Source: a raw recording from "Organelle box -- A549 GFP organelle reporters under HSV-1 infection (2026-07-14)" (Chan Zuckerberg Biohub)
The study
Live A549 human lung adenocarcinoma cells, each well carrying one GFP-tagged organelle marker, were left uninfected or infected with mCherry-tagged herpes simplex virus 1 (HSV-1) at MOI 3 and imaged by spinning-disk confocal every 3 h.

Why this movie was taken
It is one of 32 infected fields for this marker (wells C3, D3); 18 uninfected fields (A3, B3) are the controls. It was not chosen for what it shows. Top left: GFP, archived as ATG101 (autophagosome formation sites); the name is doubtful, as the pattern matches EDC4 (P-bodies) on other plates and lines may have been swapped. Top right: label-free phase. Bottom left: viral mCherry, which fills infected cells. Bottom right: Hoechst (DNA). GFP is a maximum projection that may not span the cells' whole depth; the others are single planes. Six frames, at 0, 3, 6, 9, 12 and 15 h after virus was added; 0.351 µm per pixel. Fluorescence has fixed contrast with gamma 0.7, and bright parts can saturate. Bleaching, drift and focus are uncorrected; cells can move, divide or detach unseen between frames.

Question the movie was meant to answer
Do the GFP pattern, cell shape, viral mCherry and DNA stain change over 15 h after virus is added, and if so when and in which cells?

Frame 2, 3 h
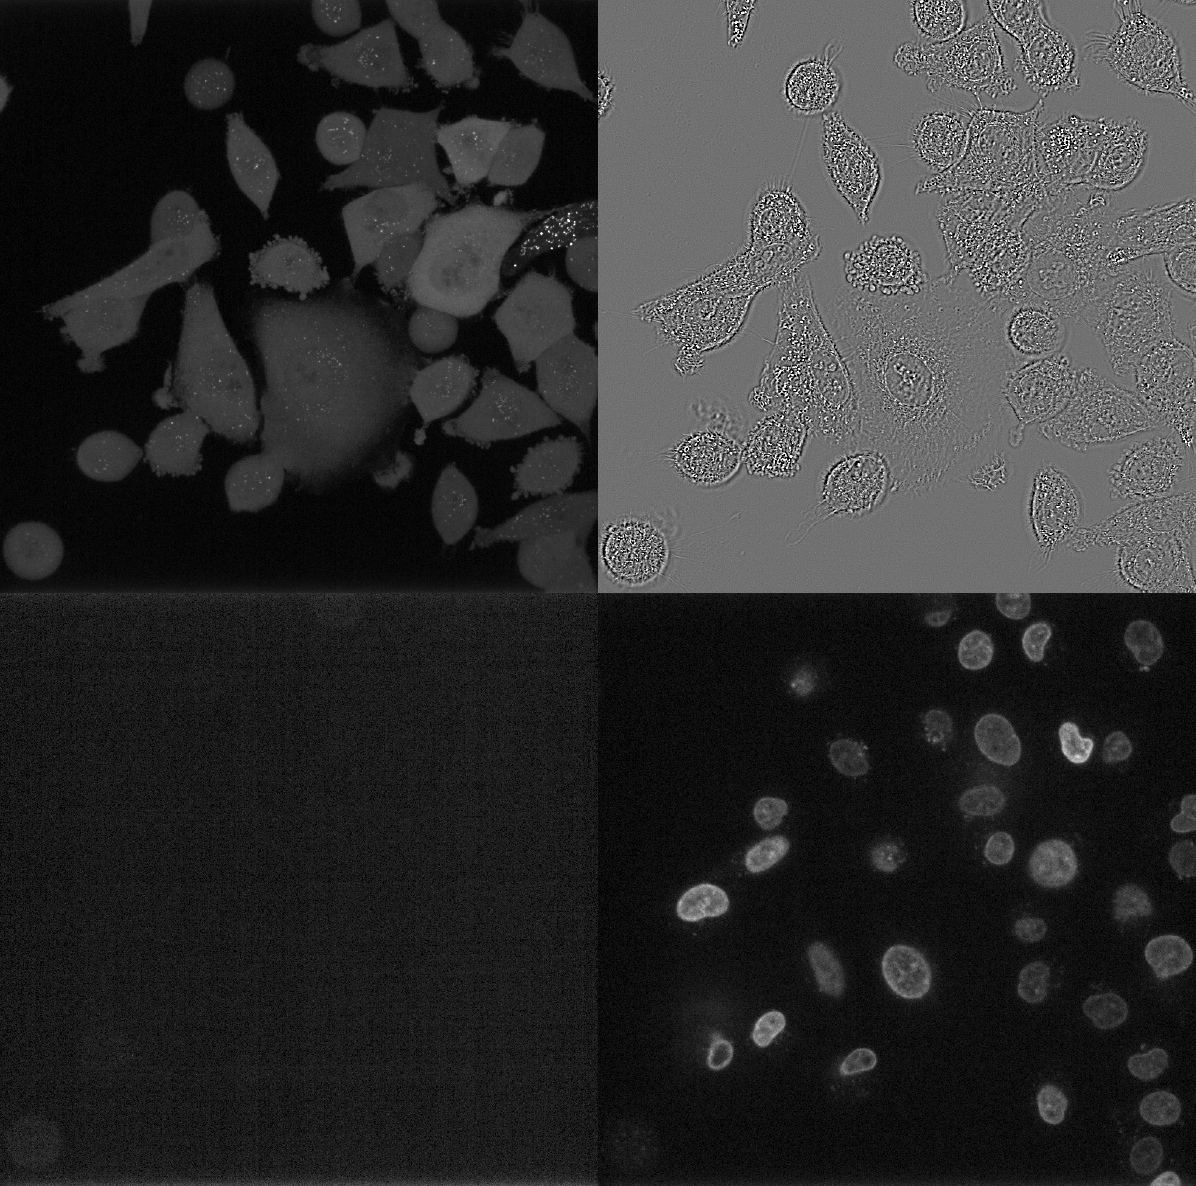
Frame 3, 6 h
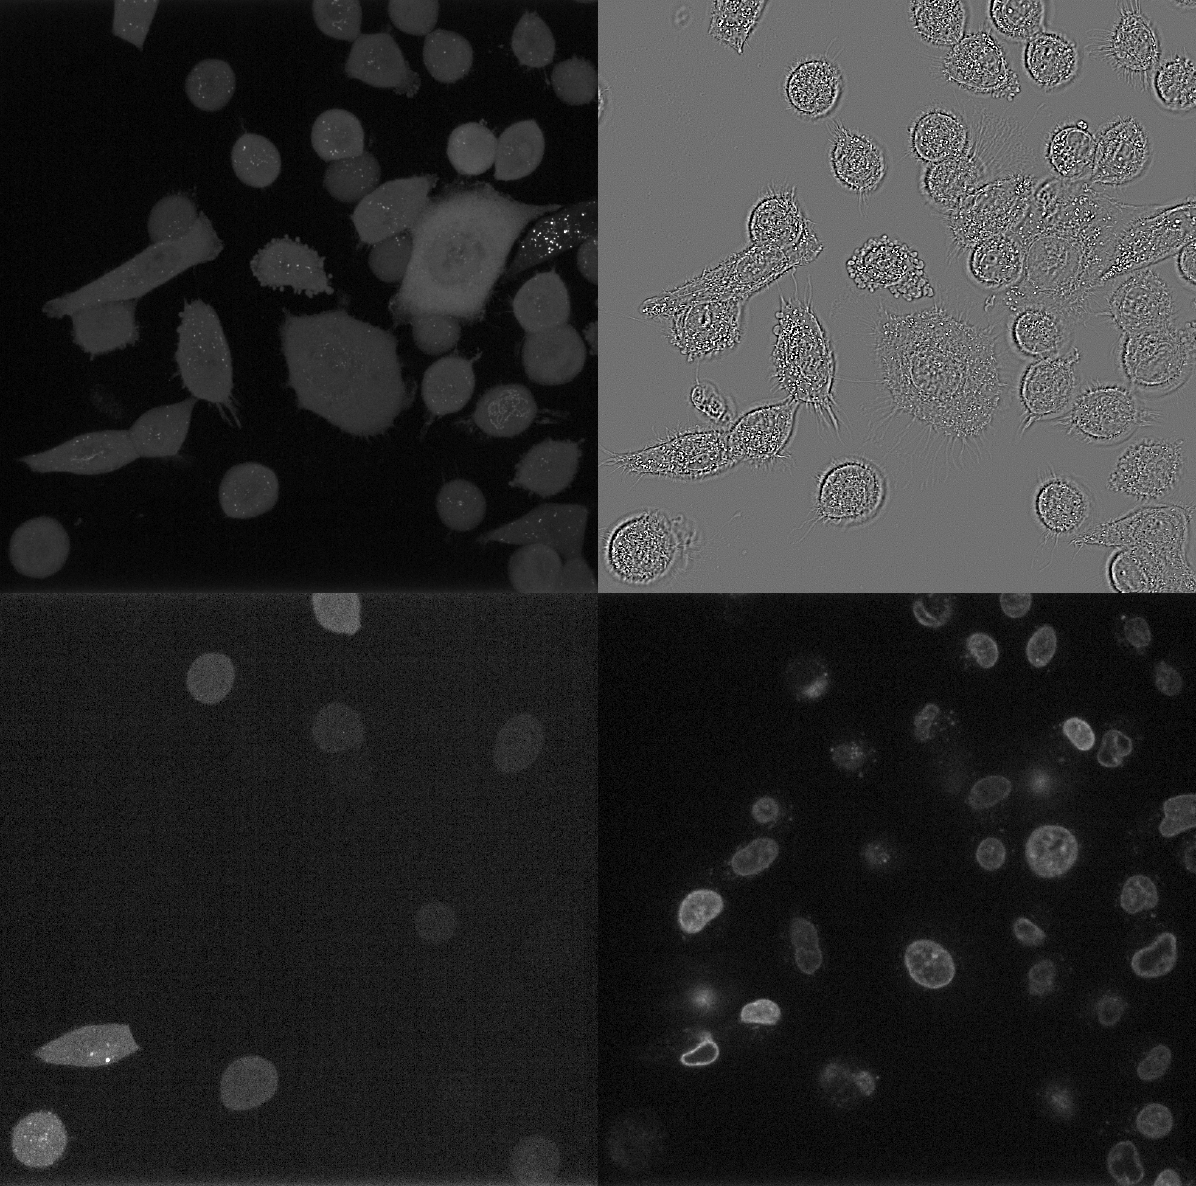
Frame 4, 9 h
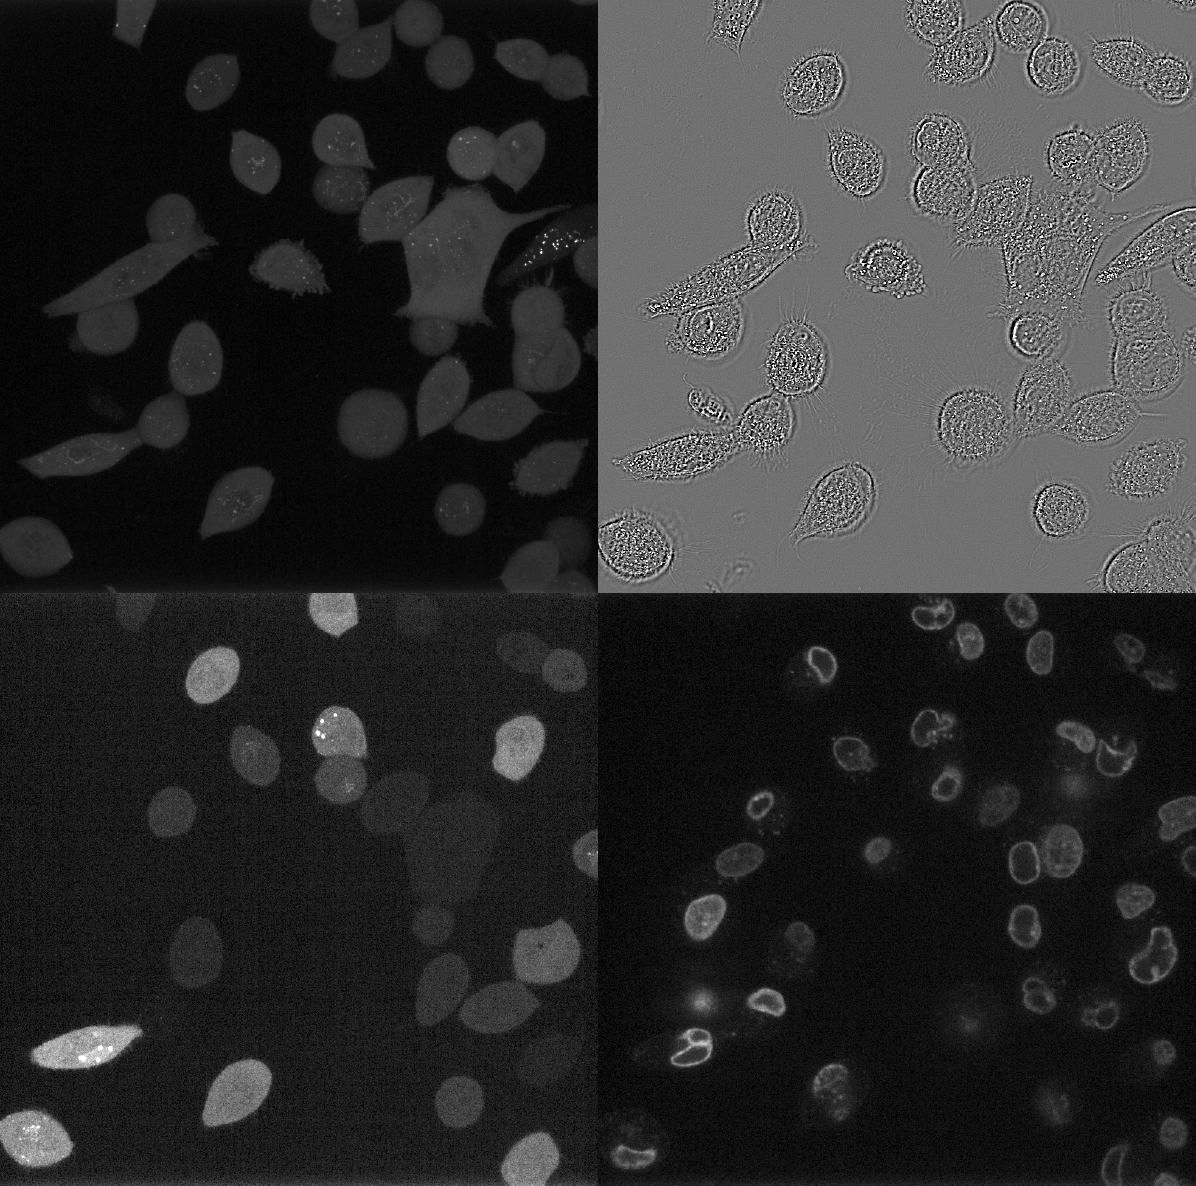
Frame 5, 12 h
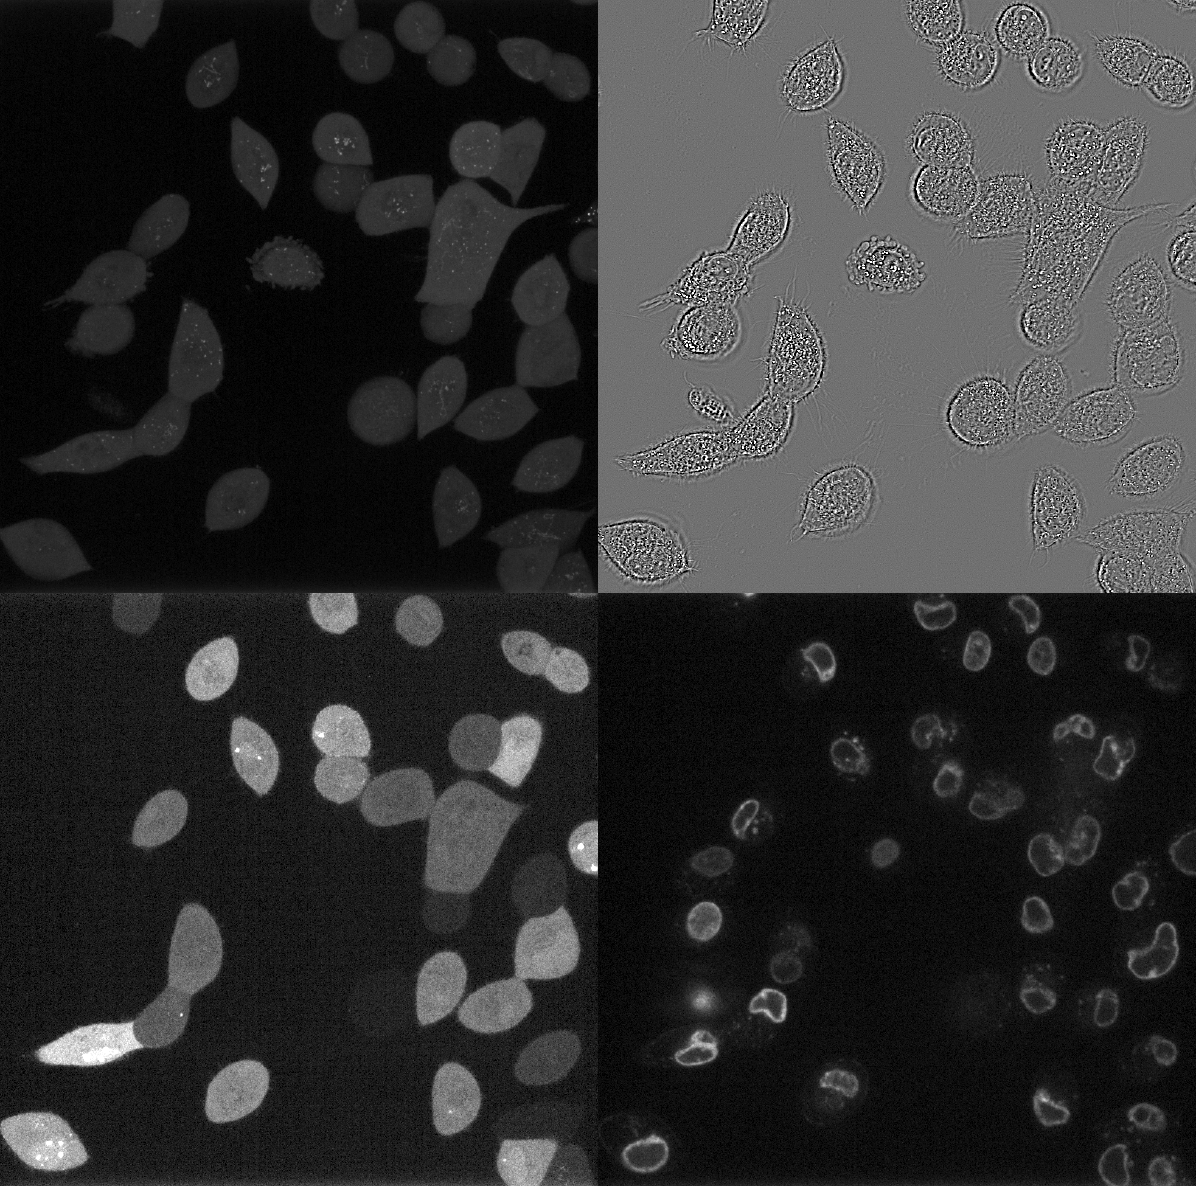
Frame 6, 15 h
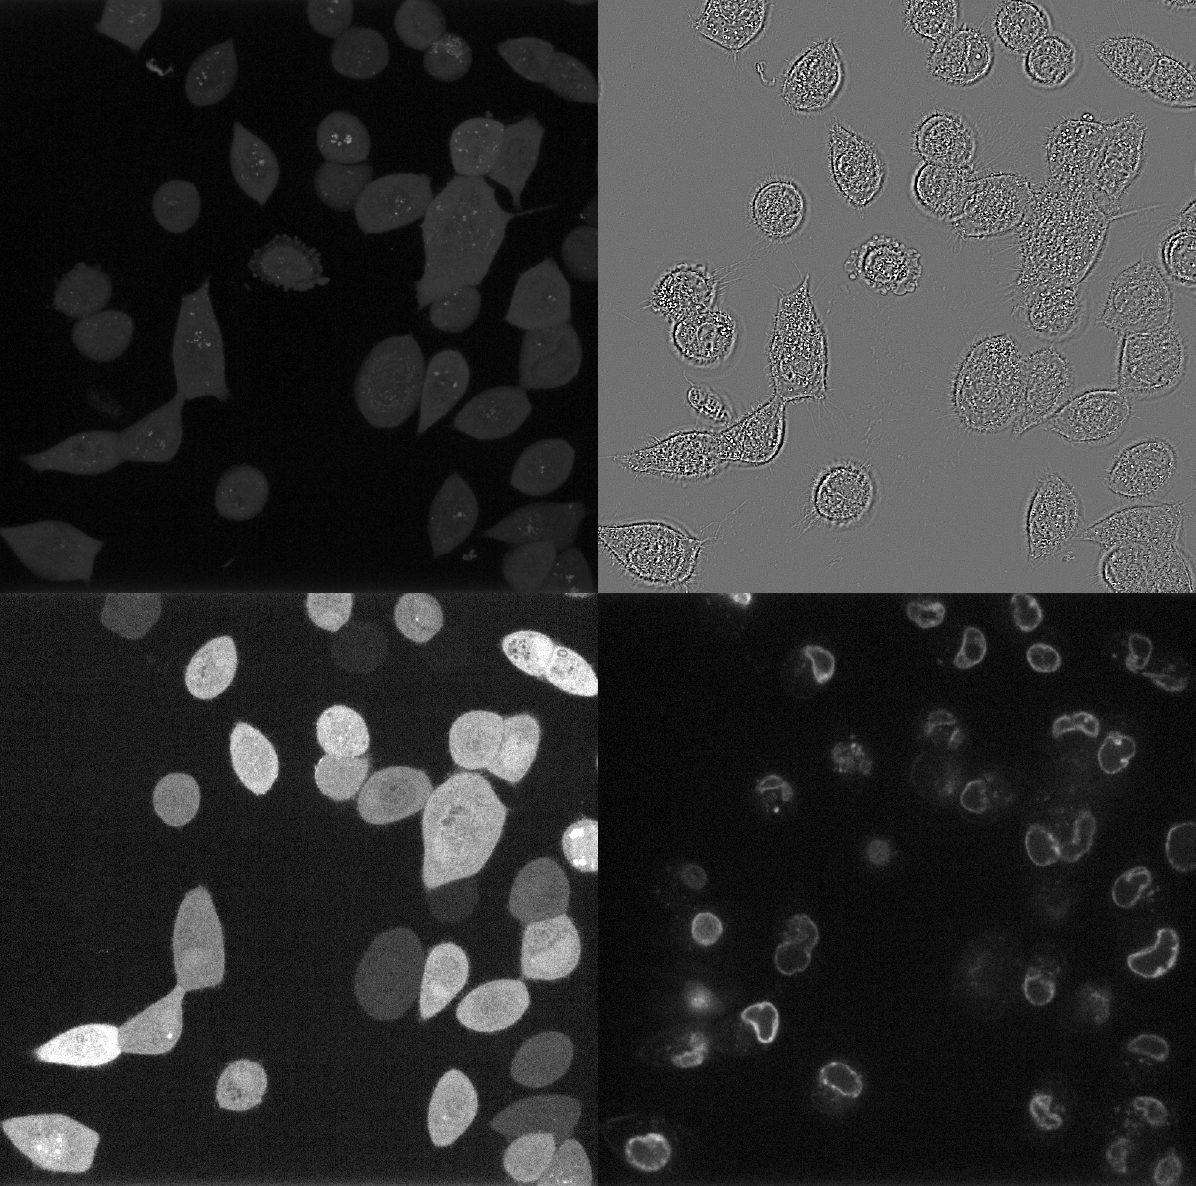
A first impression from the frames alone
A transient GFP meshwork appears around reporter onset. Seen: the marker changes from dots to a mesh over or around the nucleus when mCherry is absent or just emerging; in the 6 h cell the mesh is gone by 9 h, when it is mCherry-positive. The notes report the same in two other infected fields and no comparable mesh in the uninfected fields checked. Neither a P-body nor an autophagy initiation protein is expected to form a network. Inference: brief recruitment to ER, intermediate filaments or microtubules at an early stage of infection, which could mark stage before the reporter does.

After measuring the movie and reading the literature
GFP briefly forms a perinuclear network during herpes infection
In some herpes-infected cells, a green-tagged protein that is normally diffuse with small dots briefly gathers on a ribbon or network beside the nucleus, usually within about three hours of the virus's own red signal appearing, and this was not seen in the two uninfected fields checked.

What cannot be said comes first. There is no organelle marker, the line's identity is in doubt, and there are no z-stacks, so neither the protein nor the membrane is known. The tests that would settle this (sequencing, Golgi and mitochondrial markers, 15-min stacks, mock-rounded controls, STING or ATG16L1 loss) cannot be run here.

The pattern itself is real. In cell A, perinuclear dots at 0 and 3 h become a looping network at 6 h, with mCherry at about background, and the network is gone at 9 h as mCherry rises. The rounded cell near the top gains a crescent beside its nucleus at 15 h; the giant cell's mesh is present but weaker. Similar structures occur in all three other infected fields, across two wells, and in neither uninfected field. Pasted-in meshes show that strong control examples would mostly be found and weak ones often missed.

Timing holds, but loosely. Of 13 core cells, 12 show their first mesh within one frame of their own reporter onset (6.6 expected, p about 0.002), at any of four thresholds. With weaker candidates and two cells first met in label-hidden scoring, 18 of 20 do. One cell never turned red in the film; one border cell was 6 h late. In 240 shuffled tiles, clear meshes occurred in 10 of 120 red cells and 0 of 120 non-red (p=0.0016). Yet barely red and bright cells did not differ (6 and 4 of 60), and a lenient score favoured bright ones. The mesh therefore goes with the period around and shortly after onset; it is not shown to forewarn of it. Some cells hold it for two frames or longer.

The scaffold is inferred from shape. One-sided crescents and ribbons in nuclear concavities suggest Golgi or nearby secretory membrane, and HSV-1 is known to gather organelles round the Golgi and then fragment it. Two cells instead have networks all round the nucleus, so mitochondria or ER stay in play. Projection could join or smear dots, but long branched ribbons, also in spread cells, and their absence from dot-rich controls make that unlikely.

If the line is LC3B, this resembles known Golgi-LC3 lipidation; ATG101 would be more surprising. No paper comes with the record, and no opened passage describes this network in HSV-1 infection, though the P-body and ULK-Golgi searches were refused.

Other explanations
1. Mitochondria (about 18%). For: similar calibre, networks all round the nucleus in two cells, mitochondria gather round the Golgi at the early-to-late transition. Against: single thin ribbons with empty cytoplasm elsewhere. Needs a mitochondrial dye; cannot be run.

2. ER, intermediate filaments or microtubules, the first reader's guess (about 17%). For: long smooth strands in the C3_12 giant, circumferential network in a C3_3 cell. Against: no radial array or peripheral reticulum.

3. Projection or motion smear (about 5%). For: GFP is a maximum projection over time and depth, dots precede the mesh, and no z-stack can be checked. Against: long smooth branched ribbons, also in spread cells; dot-rich controls lack them.

4. Rounding or stress rather than infection stage (about 10%). For: infected cells are sparse and rounded; controls are flat. Against: spread and elongated cells show it; infected mCherry-negative tiles gave 0 of 60 clear meshes.

5. Bleed-through or saturation (<2%): excluded by barely red cases, grey levels well below 255, and neighbours without mesh in the same frame.

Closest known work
Nearest opened: PMC7948757 (passages), HSV-1 dual-reporter staging in HFF. Same: single-cell staging, organelles gather round the Golgi at the early-to-late transition, Golgi then fragments. Differs: passages read show no recruitment of a soluble autophagy or P-body protein.

PMC11535212 (passages): GFP-LC3B goes to the trans-Golgi under Golgi stress, needing ATG16L1 but not FIP200/ULK. Same kind of event; DLK1 or drugs in HeLa, no virus in passages read.

PMC9417302 (passages): STING trafficking through ERGIC/Golgi drives LC3 lipidation; HSV-1 stimulates lipidation. No live ribbon tied to reporter onset in passages read.

PMC4403807 (passages): GFP-LC3 puncta unchanged at 2 and 24 h in HSV-1-infected MEFs; fixed times would miss a transient.

PMC12294389 (passages): GFP-LC3 in HSV-1 cells gives cytoplasmic puncta; no ribbon in passages read.

PMC6418312, PMC9931213 and PMC6504893: search summaries only, not opened.

Left as new: a short-lived perinuclear network of this line's GFP, near reporter onset, in single living HSV-1-infected cells.

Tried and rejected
Dot connectivity and unfiltered line density were dominated by dot clusters, debris and borders; a check returned nothing. The continuity filter ranked cell A's mesh first but many hits in both groups were cell edges (34 in B3_6 at the lowest cut-off, none a mesh by eye), so its counts are not used. Candidates C3_12 (460,180) and (165,485) were rejected as dots or short strands, then put back for sensitivity; C3_3 (270,480) was rejected as blobs. Bulk depletion of diffuse GFP into the mesh was not shown: it falls over time in most followed cells anyway. The two last searches were refused. Per-cell incidence was not measured: at the last frame 65 of 79 segmented infected nuclei were red, so 20 followed mesh cells is a minority of those seen, though 3 h sampling could miss most brief events.

